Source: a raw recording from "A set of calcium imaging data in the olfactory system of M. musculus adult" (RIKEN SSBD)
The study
In vivo two-photon GCaMP imaging of the adult mouse olfactory system, from sensory neurons to mitral/tufted cells, comparing activity during nasal airflow and during odors at several dilutions.

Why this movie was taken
It is one trial of a concentration series that also includes octylamine and blank (no odor) trials. The mouse is living and tracheotomized, with artificial sniffing, one cycle per 0.6 s (inferred). GCaMP3 (brighter when calcium rises) is in mitral/tufted cells; that these are dendrites in glomeruli is inferred. The odor is 'Pna', probably phenethylamine, at 1:8100 (read from the file label). Both panels show the same 509 x 24 µm strip. Top: fluorescence, gray, lightly smoothed. Bottom: dF/F against the mean of 37-42 s, blurred: black no change, red +30%, yellow +80%, white +150% or more, blue -25%, cyan -50%. 377 frames, 0.106 s apart, each the mean of 3 scans, cover 37.0-76.9 s of a 77 s recording. Odor times are unknown, so the baseline may not be odor-free. Motion and bleaching are not corrected, and the detector offset is not subtracted.

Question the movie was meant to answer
Does mitral/tufted cell fluorescence change during a trial with this odor dilution, and if so where, when and in which direction?

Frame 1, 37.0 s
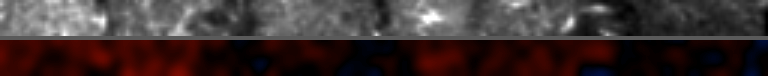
Mitral and tufted cells, the output neurons of the olfactory bulb, each send an apical dendrite into a single glomerulus, where axons of sensory neurons expressing the same odorant receptor release glutamate onto them. The strip probably crosses several such dendritic tufts: patches of GCaMP3-filled neuropil are separated by darker gaps that could be glomerular borders, unlabelled cell bodies or vessels. Calcium entering during synaptic drive and spiking brightens GCaMP3, while local interneurons can hold the same cells below their resting activity. In other work, sensory neurons also respond to airflow itself, more in some glomeruli than others [PMC13116878], so artificial sniffing every 0.6 s may drive these dendrites rhythmically even without odor. The trial asks whether dilute Pna, probably phenethylamine, adds excitation or suppression to that ongoing activity, and in which glomeruli.

At this moment the dendrites show no strong response. Several tufts, mainly toward one end and in the middle of the strip, sit slightly above their own 37-42 s mean, by about 5-7% averaged over each tuft and at most about 13% in small patches, while the others are near it. That modest, widespread excess could be one phase of airflow-locked calcium, or slow drift or bleaching; a single frame cannot separate them. Resting brightness reflects indicator amount as well as calcium, so the brightest spots need not be the most active.

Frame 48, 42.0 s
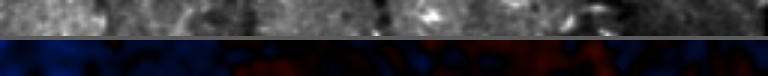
The mitral and tufted cell dendrites keep swinging around their own mean with the artificial sniff, without sustained excitation or suppression. The excess at 37.0 s has gone, and the tufts toward the end that was raised now sit about 3-5% below baseline. In between, calcium rose and fell once every 0.60 s, by about 11% in the outermost tuft, 8% in the central ones and 4% in the broad tuft, while the far, dim tuft barely moved. Such regular cycling is not bleaching or slow drift, and the tissue shifts by less than 0.1 µm with it, so airflow-driven glutamate release from sensory neurons is the likely source.

The drive is not uniform. The central tufts lag the outermost one by only about 0.06 s, and the broad tuft lags it by about 0.1 s. At 38.7 s the outermost patch rose mostly alone; at 41.1 s its neighbour rose by about 10%, more than on other sniffs, while the outermost patch barely did and the broad patch beyond stayed near its mean. Separate glomeruli receiving different receptor inputs, shaped by local inhibition, could behave this way, and a brief spontaneous burst could explain the 41.1 s event. Nothing here can be assigned to Pna.

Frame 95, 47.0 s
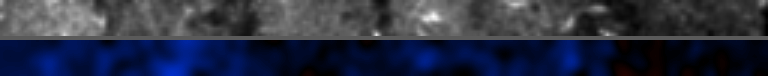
One part of the mitral/tufted population slips below its usual calcium level, on top of the continuing sniff rhythm. Until about 44.4 s the dendrites only cycled: the outermost tuft and the bright central ones rose by about 3-4% at 43.7 s and were down again within a fraction of a second. The tuft next to the outermost one, crossed by bright dendrite-like processes, then stayed mostly below baseline from 45.3 s and reached about -9% overall, and -13 to -17% at the processes, at 47.0 s. By then the outermost and central tufts were also about 6-7% lower, while the far, dim tuft stayed near its mean.

The shared part looks like a sniff trough. The neighbour's slower sag could come from less airflow-driven excitation, or from inhibition by periglomerular and granule cells. Sideways movement is too small to explain it; a slight local focus change remains possible, since the processes dim as well. Bleaching alone fits poorly with so uneven a fall. Whether this is suppression by Pna depends on whether it persists; no tuft shows sustained excitation.

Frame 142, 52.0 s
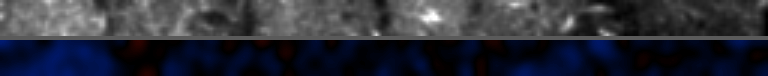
The mitral/tufted dendrites keep following the sniff, and the dip seen at 47.0 s now separates into two parts. The outermost and central tufts rebounded to slightly above baseline by 47.8 s and were low again at 48.7 s, so their share of that dip was a trough of the 0.60 s rhythm, which runs on through this period as airflow-driven excitation would.

The tuft beside the outermost one behaved differently: it stayed low at 47.8 s while those others rose, and remained so through 49.5 s. It was near its mean by 50.3 s, dipped with most tufts at 51.1 s, and is near its mean again now. A few seconds of weaker receptor input or stronger local inhibition could explain this, and the selectivity argues against global dimming; local focus shift remains possible. The outermost tuft still cycles, but its average has slipped by about 6% since 37-42 s. Slow decline of the same tuft also occurs in the blank trial of this field, so it need not involve odor. No tuft shows sustained excitation, and without odor times the dip cannot be assigned to Pna.

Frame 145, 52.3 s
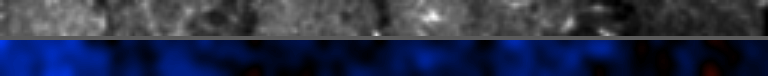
Calcium is falling in much of the mitral/tufted population, most clearly in the outermost tuft. That tuft was already mildly low and sinks stepwise over about 0.3 s from -7% to about -15%, with its lowest patches near -19%. The tuft beside it and those on the far side of the centre follow, mostly in the last 0.2 s, to about -7 to -8%, and the bright central dendrites dim too. The broad tuft between them rises slightly at 52.1 s, then slips back to or just below its mean, while the far, dim tuft stays mixed around its own.

The fall lasts about half a 0.6 s cycle and takes its place in the rhythm already running, so it is probably the declining phase of airflow-driven excitation, with calcium clearing and GCaMP3 relaxing over a few hundred milliseconds. Interneuron inhibition could deepen it. The outermost tuft goes lower than at 47.0 s because its whole cycle has slipped downward; the other tufts reach about the same depth as then. Only persistence beyond a cycle would suggest suppression, by Pna or otherwise.

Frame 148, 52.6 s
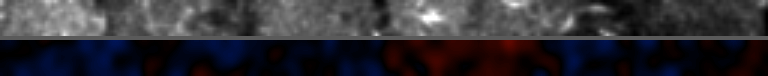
The mitral/tufted dendrites regain their calcium within about 0.3 s, so the dip just described was brief and not sustained suppression. The outermost tuft starts recovering first and is back near its mean by 52.6 s. The bright central tufts are still low, if anything slightly lower, at 52.4 s, then swing from about -9% to about 3% above baseline in the next 0.2 s, with patches near 8%. That rise stops at the dark gap beside the central tufts: the broad tuft across it barely moves and stays at or slightly below its mean, and the far, dim tuft remains mixed.

Fall and recovery together take about 0.6 s, matching one artificial sniff and the cycles before it. Renewed airflow-driven input from sensory neurons, or release from local inhibition, probably refills these dendrites with calcium, with different timing and strength in each glomerulus. The sharp boundary supports separate units and argues against uniform dimming. Nothing here points to Pna.

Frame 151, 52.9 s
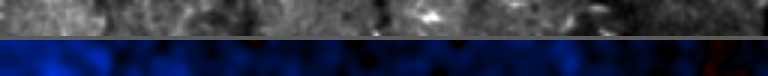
Calcium falls again across most of the mitral/tufted dendrites, so the recovery lasted only part of a cycle. The outermost tuft turns first: it is slipping by 52.7 s, while the central tufts still hold their small excess, and reaches about -12% by 52.9 s, with patches near -18%. The central tufts lose their excess at 52.8 s and end about 6% below their mean. The broad tuft, which barely joined the last rise, now sinks mildly too, while the far, dim tuft stays mixed.

This trough comes about 0.6 s after the one at 52.3 s, and the outermost tuft again turns slightly before the central ones; over the trial so far that lead averages only about 0.06 s. Repetition at the sniff interval fits airflow-driven excitation, probably reaching each glomerulus with its own small delay and waning as calcium clears between sniffs. Sideways tissue movement at this rhythm is below 0.1 µm, too little to dim whole tufts, though movement in depth is not measured. There is still no odor-like response.

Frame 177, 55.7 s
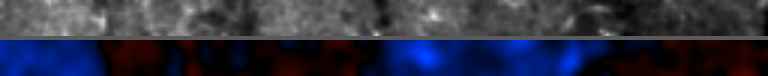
The central mitral/tufted dendrites lose calcium and skip a sniff: the first break in the shared rhythm. Through about 55.1 s all tufts cycled every 0.6 s, the outermost around a lowered mean of about -9%, and the central tufts returned to baseline with each upswing. From 55.25 s the central tufts sink instead, and at the next due upswing they keep falling, to about -12% overall and -25% at the brightest dendrites by 55.7 s. The fall stops at the dark gap beside them. Across it, the broad tuft and the one next to the outermost make only an ordinary upswing, about 2% above their means, and the far, dim tuft edges up by 2-3%. The outermost tuft also blunts its upswing.

Loss on one side of a sharp gap argues against uniform dimming or a whole-field focus shift. Stronger periglomerular or granule-cell inhibition, or loss of airflow-driven input, could silence the central glomeruli selectively. About a third of mitral/tufted cells are reported to be suppressed by odors [PMC6597857], so this could be the start of a Pna response. In the blank trial the same tufts also dip from about 55.2 s, less deeply, so part of the loss may come with the switch of air stream rather than the odor.

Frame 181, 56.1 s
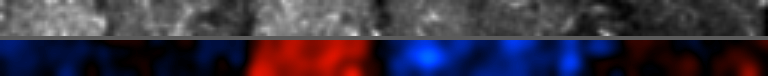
One tuft is now clearly excited: the mitral/tufted dendrites of the broad tuft, among the least responsive to the earlier flicker, gain calcium together. They sit at their mean until 55.9 s, then climb to about 8% at 56.0 s and 20% at 56.1 s, with patches near 27%. The rise fills the tuft and stops at the dark gaps on both sides, as expected if one glomerulus receives a burst of glutamate from sensory neurons sharing a receptor; its dendrites probably depolarize and spike together. The blank trial shows no such rise here.

The central tufts stay about 12-13% low throughout, and 25-30% low at the brightest dendrites, which strengthens the case for real suppression or lost drive, although it began before this excitation and so cannot be caused by it. The outermost tuft recovers most of its loss by 56.1 s, with the sniff cycle.

Such glomerulus-specific, opposed changes are hard to explain by movement and could be the onset of a Pna response, but persistence over further sniffs is still needed.

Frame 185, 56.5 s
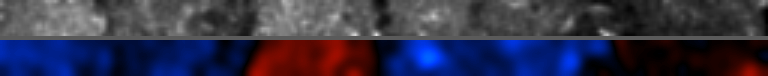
The excited glomerulus holds its calcium but has passed its first peak: mitral/tufted dendrites of the broad tuft reach about 22% above baseline at 56.2 s, then ease to about 13% by 56.4 s and stay there at 56.5 s. A burst of receptor input that wanes between sniffs, with GCaMP3 and calcium relaxing slowly, would give this partial fall; feedback inhibition could add to it.

The central tufts stay about 11-13% low throughout, deepest, near -30%, at the brightest dendrites. They have now been low for longer than one 0.6 s cycle, without the rebound seen at 52.6 s. This favours a real change in their drive, either interneuron inhibition or lost airflow-driven input.

The outermost tuft and its neighbour, near or slightly below their means until 56.3 s, sink together to about -12% and -7%, another sniff trough. The far, dim tuft remains only mildly raised, by 3-6%. The opposed pattern increasingly resembles a Pna response, though odor timing is unknown.

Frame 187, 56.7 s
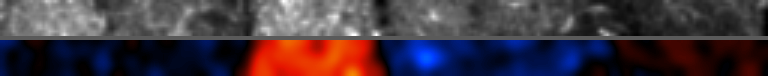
The excited glomerulus receives a second, larger burst of drive: its mitral/tufted dendrites jump from about 13% above baseline to 29% in a single 0.1 s step, then to about 36% by 56.7 s, with patches near 48%. This climb starts about 0.6 s after the first one, as expected if each artificial sniff brings another volley of glutamate from its sensory neurons. Because calcium and GCaMP3 had not relaxed fully, the second volley probably adds to the first, though stronger receptor input could also contribute. The whole tuft brightens within its borders, which fits one glomerulus responding as a unit.

The central tufts remain about 10-13% low and show only a small ripple, so their suppression spans both volleys. The outermost tuft and its neighbour return to near their means, again about 0.6 s after the previous recovery, so that loss was a sniff trough rather than spreading inhibition.

Repeated, growing excitation beside persistent suppression makes a Pna response more likely, though odor timing remains unknown.

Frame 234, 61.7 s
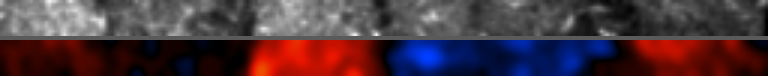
The excited glomerulus answers every sniff, and its volleys grow and then wane. Its mitral/tufted dendrites peak once per 0.60 s, at about 50% above baseline at 57.4 s, 55, 60 and 64% on the next sniffs, then 66-67% on three sniffs from 59.7 to 61.0 s, falling each time to between 20 and 40%. The next volley, at 61.5 s, adds little and reaches only 38%, and the tuft is at about 26% by 61.7 s. Residual calcium and growing receptor drive together would build the early peaks; odor ending or receptor adaptation would cut the last. These volleys peak about 0.15 s earlier in the sniff cycle than the same tuft's weak flicker did before, as if odor makes its input arrive sooner.

The central tufts stay about 6-12% low, 20-28% at the brightest dendrites, and their sniff rhythm is halved, as reduced airflow drive or interneuron inhibition would give. The far, dim tuft climbs slowly to about 10%, then 18% at 61.0 s, a weaker recruitment that could reflect lower receptor affinity.

The outermost tuft keeps cycling but around -3%, up from about -8% before, and reaches 10% at 61.6 s. The blank trial shows neither this lift nor the strong volleys, which supports a Pna response.

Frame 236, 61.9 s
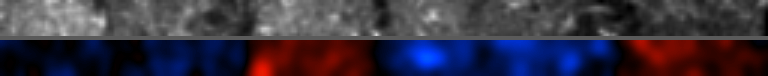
The excited glomerulus keeps losing calcium: its mitral/tufted dendrites fall from about 26% above baseline to about 11% within 0.2 s, and only a small spot at one edge stays near 25-30%. The outermost tuft and its neighbour sink at the same time, from slightly above their means to about -2 to -4%, and the far, dim tuft eases from 14 to 9%. This shared downswing, well within one 0.6 s cycle, has the timing of a sniff trough, with receptor input pausing while calcium clears. It is no steeper than the falls between earlier volleys, so ordinary clearance is enough to explain it.

The central tufts stay about 10-12% low, and up to 27% at the brightest dendrites, so their suppression continues. The excited tuft is lower than in any trough since its second volley, and the volley before this fall was already weak, so its drive seems to be waning, through receptor adaptation or the end of the odor. Whether it rebounds with the next sniff will separate a trough from a declining response.

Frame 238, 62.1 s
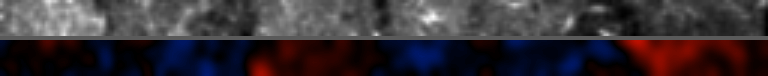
The two opposed responses now shrink together: the central mitral/tufted dendrites regain calcium while the excited glomerulus keeps losing it. The central tufts climb from about 12% below baseline to about 3% below in 0.2 s, mostly in the last 0.1 s, their smallest deficit since the suppression began. Weakening interneuron inhibition or returning airflow-driven input could do this; in the blank trial the same tufts recover from their shallower dip at about this time, so the stimulus period has probably just ended.

The excited tuft slips to about 5% above its mean, except for the edge spot, still near 15-20%. The outermost tuft returns to near its mean, as at 56.1 and 56.7 s, when the excited tuft rose with it. This time it does not, which suggests withdrawn receptor drive rather than a pause between sniffs.

The far, dim tuft holds at about 8-10%, with patches near 18%, so not all excitation fades at the same rate. A late sniff volley remains possible until another cycle passes.

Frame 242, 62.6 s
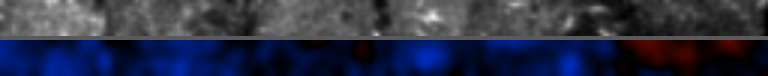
The excited glomerulus has lost its response: its mitral/tufted dendrites slip to their mean by 62.4 s and about 3% below it by 62.6 s, and the edge spot fades too. More than a sniff length has passed since their last, weak volley, with no new one. Meanwhile the outermost tuft and its neighbour sink to about -8 to -10% by 62.5 s, some 0.6 s after their last trough, so the airflow rhythm continues. That points to receptor drive being withdrawn, through odor ending or adaptation, rather than to a pause between sniffs.

The central tufts reach about -2% at 62.2 s, then fall back to about -9% by 62.6 s, deepest, near -17%, at the brightest dendrites. Full swings of this kind were absent during the suppression, so the sniff rhythm is returning to them and this fall is the shared trough, though some inhibition may linger.

The far, dim tuft outlasts the stronger responder but weakens from about 10% to 3%, with patches near 10%, perhaps from slower-ending input or local network activity.

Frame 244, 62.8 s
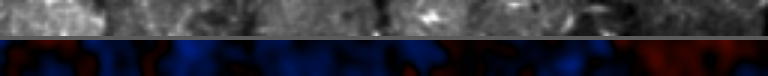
The central mitral/tufted dendrites regain calcium again, about 0.6 s after their gain at 62.2 s, so they now swing with the sniff rhythm instead of staying suppressed. The outermost tuft leads, rising from about -10% to its mean by 62.8 s. The central tufts are still about 5% low at 62.7 s, then recover to about -2% in the last 0.1 s. The same order, outermost just before central, appeared in the pre-response cycles, so airflow-driven input is probably regaining the central glomeruli, or inhibition on them is weakening.

The formerly excited tuft does not join: it stays about 3-4% below its mean through this second missed upswing, which strengthens the case that its receptor drive has ended or adapted. Mild after-inhibition could hold it there. The far, dim tuft stays about 4% above its mean, with patches near 8-10%, so its weak excitation outlasts the strong response.

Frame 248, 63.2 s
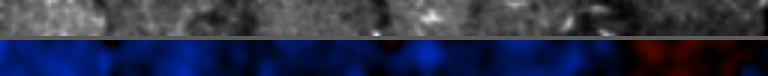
The mitral/tufted dendrites enter another shared trough, so the rhythmic flicker from before the response is back. The outermost tuft turns first: it is already slipping at 62.9 s, while the central tufts still sit near their means, and it reaches about -10 to -12% by 63.1-63.2 s, with its neighbour at -8%. The central tufts follow from 63.0 s and end near -8%, with the brightest dendrites near -16%. This low comes about 0.6 s after the one at 62.5 s and is no deeper than at 52.3 s, so waning airflow-driven input explains it without new suppression, although some odor-related inhibition may linger.

The formerly excited tuft stays about 6% low, with another upswing missed, which fits ended or adapted receptor drive, perhaps with mild after-inhibition.

The far, dim tuft keeps a patchy excess of about 3-5% and does not join the fall, which argues against uniform dimming. Slow receptor-driven decay could sustain it, but local focus drift is also possible.

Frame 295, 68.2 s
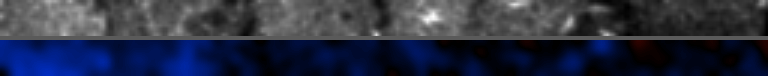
The last of the excitation drains away, and most mitral/tufted dendrites settle mildly below their baseline while still following the sniff. The far, dim tuft keeps a 4-6% excess until 64.1 s, is near its mean by 64.9 s, and afterwards shows only small patches. Its weak response therefore outlasted the strong one by about two seconds, perhaps because receptor input or local network activity ended more slowly there. The broad tuft stays about 6% low and receives no new volley, which supports ended or adapted receptor drive.

The central tufts swing between about their mean and -10% every 0.6 s, so their sustained suppression has ended and the airflow-driven rhythm remains.

The outermost tuft cycles too, but with a smaller swing and around a sinking level, from about -12 to -16%, below its level before the response. The same tuft also runs about 7-14% below its starting level at this time in the blank and other odor trials, so most of this looks like a slow decline common to the recordings, such as bleaching, focus drift or weakening airflow drive. Lingering inhibition could add to it.

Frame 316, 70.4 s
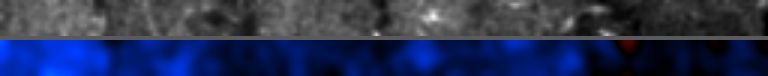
The mitral/tufted population continues its rhythmic flicker, with no new odor-like response. The central tufts swing from about -2 to -3% at 68.8-68.9, 69.4 and 70.0 s to about -9% at 69.15 and 69.8 s, and end near -10%, deepest, near -19%, at the brightest dendrites. These lows and recoveries repeat every 0.6 s, so airflow-driven glutamate release probably still drives them; sideways tissue movement is too small to give such swings.

The outermost tuft stays about 12-21% low throughout, shallowest at 70.0 s and deepest at 70.4 s. It therefore still fluctuates, but around a lowered level: perhaps weaker receptor drive, with bleaching or focus drift still possible. Its neighbour is about 7-11% low.

The formerly excited broad tuft remains about 4-7% low without any volley, and the far, dim tuft stays near its mean, so both excitatory responses remain over.

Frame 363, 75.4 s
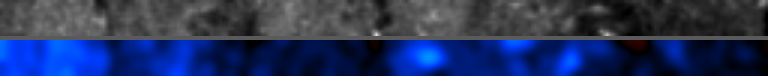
The mitral/tufted dendrites lose their rhythmic flicker and settle at a low, steady calcium level, without new excitation. After a last upswing at 70.0-70.1 s the next one never comes. By 71.3 s the brightest central dendrites have dropped to roughly -35%, the central tufts as a whole to about -15%, and the outermost tuft to about -27%. All then hold almost unchanged through 75.4 s, with no measurable 0.6 s rhythm.

The simplest explanation is that artificial sniffing stopped near 70.2 s, removing airflow-driven glutamate release and letting calcium fall to a floor; there is no airflow record, but the blank and other odor trials of this field lose their rhythm at the same time. That regularity also argues against a chance focus step. The losses scale with how strongly each tuft had followed the sniff: about 27, 15 and 13% in the outermost, central and neighbouring tufts, but only 7% in the broad tuft and 5% in the far, dim one, so airflow probably drove glomeruli unequally. The central loss during the odor-like response does not exceed this floor, so reduced airflow drive could account for it.

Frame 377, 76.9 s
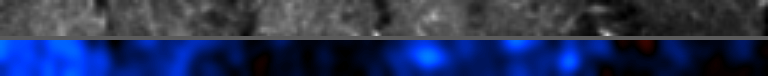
The mitral/tufted dendrites stay at their low calcium floor to the end of the trial, with no event in any tuft. The outermost tuft holds at about -25% and the brightest central dendrites near -35%. The broad tuft creeps up from about -5% toward -2%, and the far, dim tuft stays about 4% low, with small patches that come and go, as expected from noise in weak signal.

No 0.6 s rhythm can be found in any tuft. This supports the view that artificial sniffing stopped a few seconds earlier. The 37-42 s baseline would then include airflow-driven calcium, and these negative values would mark its loss rather than active inhibition. Bleaching should have kept lowering the signal, whereas it is flat or slightly rising.

Only the broad tuft was strongly excited in this trial, at about 56-62 s. The blank trial lacks that response and a second Pna trial repeats it, so Pna is the likely cause, though the odor times are unknown.

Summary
Sensory neurons sharing a receptor release glutamate into one glomerulus, exciting its mitral/tufted dendrites, while periglomerular and granule cells can inhibit these cells. Until about 55 s, the dendrites followed the artificial sniff, rising and falling every 0.60 s, by about 10% in the outermost tuft, 8% in the central tufts and 3% in the broad tuft.

From 55.3 s the central tufts sank to about -12% (-25 to -30% at their brightest dendrites) and their rhythm halved. The broad tuft beside them was excited from 56.0 s, with one volley per sniff: peaks grew from 22% (56.2 s) to 66-67% (59.7-61.0 s), and the last, at 61.5 s, reached only 38%. The far, dim tuft rose slowly to 10-18%, and the outermost tuft's average lifted by about 5%. The strong excitation was gone by 62.4 s, probably because the odor ended; the weak one lasted to about 64.5 s. The central rhythm returned from 62.2 s. Just after 70 s it stopped everywhere, and calcium fell to a steady floor, probably because artificial sniffing ceased.

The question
The movie answers yes for this trial. Mitral/tufted dendrites of the broad tuft are strongly excited at about 56-62 s (56.7 s frame), and the far, dim tuft weakly until about 64 s (62.8 s frame). The central tufts average about 10% low from 55.5 to 61.9 s. Opposed signs across a sharp border, and sideways shifts below 0.1 µm, argue against bleaching, movement or whole-field focus shift.

Comparison with other trials of the same field supports Pna as the cause of the excitation: the blank shows none in the broad tuft, Pna 1:900 repeats it with the same timing and size, and octylamine drives the far tuft instead. The central loss is less specific: in the blank these tufts also dip, by about 4-5%, at 55.4-61.6 s, so perhaps half comes with the change of air stream. Odor times are still not recorded, and each condition is one trial. The late fall (76.9 s frame) occurs in every trial viewed, including the blank, and shows that the baseline was not silent.

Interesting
1. The central loss at 55.5-61.9 s did not exceed the floor after 71 s. In the octylamine 1:300 trial these tufts lose their sniff rhythm completely and sit at about that trial's floor. Odor suppression here may therefore be lost airflow-driven excitation, not inhibition below rest; odors acting directly on sensory neurons or presynaptic inhibition could both do this. Moderate confidence. Test: record airflow, pause sniffing before the odor, image sensory axons, and block GABA receptors locally.

2. The broad tuft, most excited by Pna, barely joined the earlier flicker and fell only 5-8% after 71 s, whereas the flickering tufts lost most. Airflow and odor may drive different glomeruli, and its odor volleys peaked about 0.15 s earlier in the sniff than its own flicker, in both Pna trials. Low to moderate confidence from so few tufts. Test: vary airflow and odor separately across many glomeruli, imaging sensory axons too.

3. The far, dim tuft's excitation built slowly and outlasted the broad tuft's by about two seconds, here and at Pna 1:900. Slower receptor input or prolonged local network activity could do this, as could octylamine left from other trials, since this tuft responds to octylamine very strongly and stays raised afterwards. Low confidence. Test: repeat trials with logged odor timing, in shuffled order and with blanks between.

